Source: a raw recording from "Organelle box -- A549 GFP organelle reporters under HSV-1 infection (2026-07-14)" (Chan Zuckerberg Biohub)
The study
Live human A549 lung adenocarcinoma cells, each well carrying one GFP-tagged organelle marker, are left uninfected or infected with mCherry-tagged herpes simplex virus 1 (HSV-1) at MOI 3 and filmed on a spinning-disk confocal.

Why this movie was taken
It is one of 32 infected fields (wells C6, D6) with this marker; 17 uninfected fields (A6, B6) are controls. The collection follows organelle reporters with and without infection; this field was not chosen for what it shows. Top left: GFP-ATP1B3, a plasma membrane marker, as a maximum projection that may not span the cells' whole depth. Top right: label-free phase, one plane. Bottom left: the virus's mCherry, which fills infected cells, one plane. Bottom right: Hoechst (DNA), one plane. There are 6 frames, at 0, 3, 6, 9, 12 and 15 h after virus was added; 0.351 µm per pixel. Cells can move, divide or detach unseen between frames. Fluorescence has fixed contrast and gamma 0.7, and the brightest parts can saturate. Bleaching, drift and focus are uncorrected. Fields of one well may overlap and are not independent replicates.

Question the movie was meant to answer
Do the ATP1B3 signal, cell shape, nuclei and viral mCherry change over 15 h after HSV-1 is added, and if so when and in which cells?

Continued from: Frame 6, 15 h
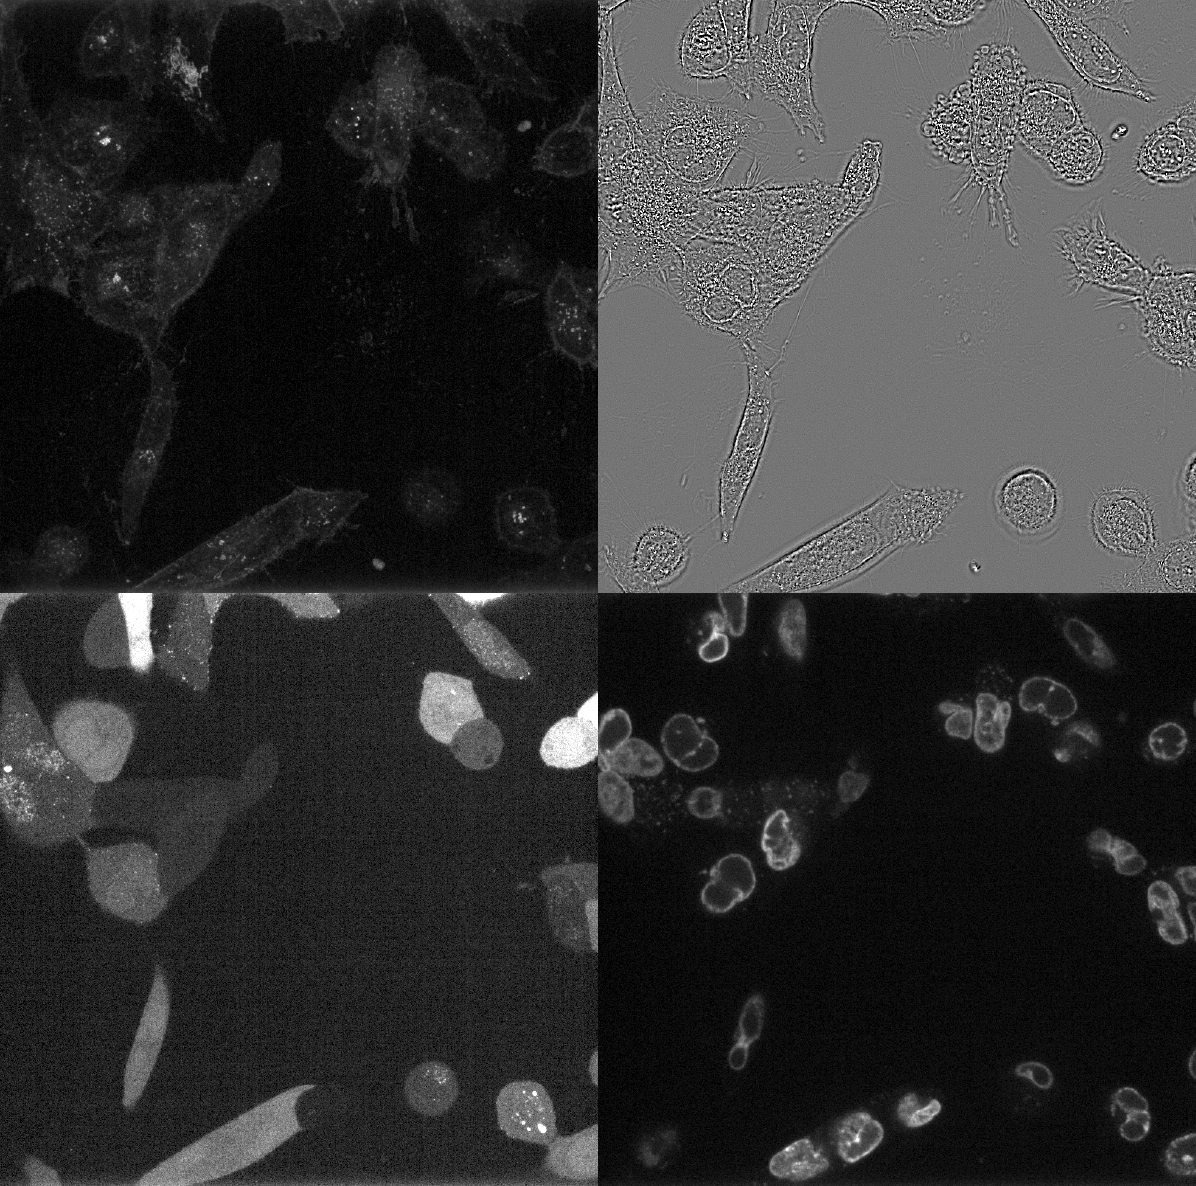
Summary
HSV-1 delivers DNA to the nucleus, takes over transcription and builds replication compartments that displace host chromatin; the infected cell later remodels its membranes and adhesion. Here an A549 sheet at 0 h has continuous ATP1B3 borders and textured nuclei. By 3 h its edge has loosened and ATP1B3 is dimmer, with no mCherry. At 6 h mCherry is first detectable, faintly, and chromatin is displaced in one of those cells and in a few that are still negative. By 9 h several cells are positive, with rimmed nuclei, and contacts have opened into gaps spanned by fibres. At 12 h mCherry is strong, nuclei are hollow and divided by septa, and some positive cells hold ATP1B3 in a few juxtanuclear clusters. By 15 h most visible cells are positive and several have rounded, but many nuclei remain, so the sheet opened mainly by retraction and migration, not wholesale lysis. Uninfected sheets do the reverse: they close their gaps and gain about ten nuclei per field. Uneven viral dose, timing of entry or host-cell state probably explains the spread in onset; in other work, onset in a standard HSV-1 infection varied by more than 3 h between cells and narrowed at higher dose [PMC5671993].

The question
Yes for all four, though not every change can be assigned to individual cells. mCherry appears at 6 h, spreads at 9 h and intensifies at 12-15 h, while hollow nuclei predominate among positive cells whose nuclei are in focus. Shape changes from 3 h, before mCherry, and includes retraction, elongation and rounding in both positive and negative cells; the round lower cell was negative while it shrank at 9 h, faintly positive at 12 h and clearly so at 15 h. Cells cover about three-quarters of the field at 0 h and half at 15 h, against nearly all of it in three uninfected fields, so the opening goes with infection. ATP1B3 falls to about a fifth by 15 h, against about four-fifths in the uninfected fields, so bleaching alone does not explain it. The fall is similar in positive and negative cells; negative cells may be infected below detection, or the whole culture may be responding. Whether synthesis, turnover or trafficking is responsible is not shown. The large ATP1B3 clusters in positive cells at 12-15 h are suggestive of altered trafficking, though finer puncta beside nuclei existed at 0 h.

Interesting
1. Nuclear remodelling can precede visible mCherry. An upper-right and a lower-right nucleus are already partitioned or hollow at 6 h, and their cells turn positive by 9 h; at 15 h central negative cells show similar chromatin. Viral replication may outpace reporter accumulation, though irregular and rimmed nuclei also occur without infection. Moderately sure. Test: stain ICP4 and ICP8, and image more often.

2. A small fusion may form at the left edge. At 15 h one continuous mCherry area, with no clear ATP1B3 border inside it, holds a hollow nucleus and two textured ones, in a cell that was negative at 12 h. Rapid expression in that cell or overlap with its positive neighbour is an alternative. Elsewhere boundaries stay sharp, including a step between two levels in the faint left cluster and the border between the positive lower-edge cell and its barely positive neighbour. Low confidence. Test: mix cells carrying different cytoplasmic dyes, or delete viral gB.

3. Retreating cells leave ATP1B3-positive strands and specks on the substrate, increasing from 6 to 15 h. These could be torn retraction fibres or migrasomes, removing some pump subunit from cells. Sure of the specks, unsure of their identity. Test: image tetraspanin-4 with ATP1B3, with and without virus.

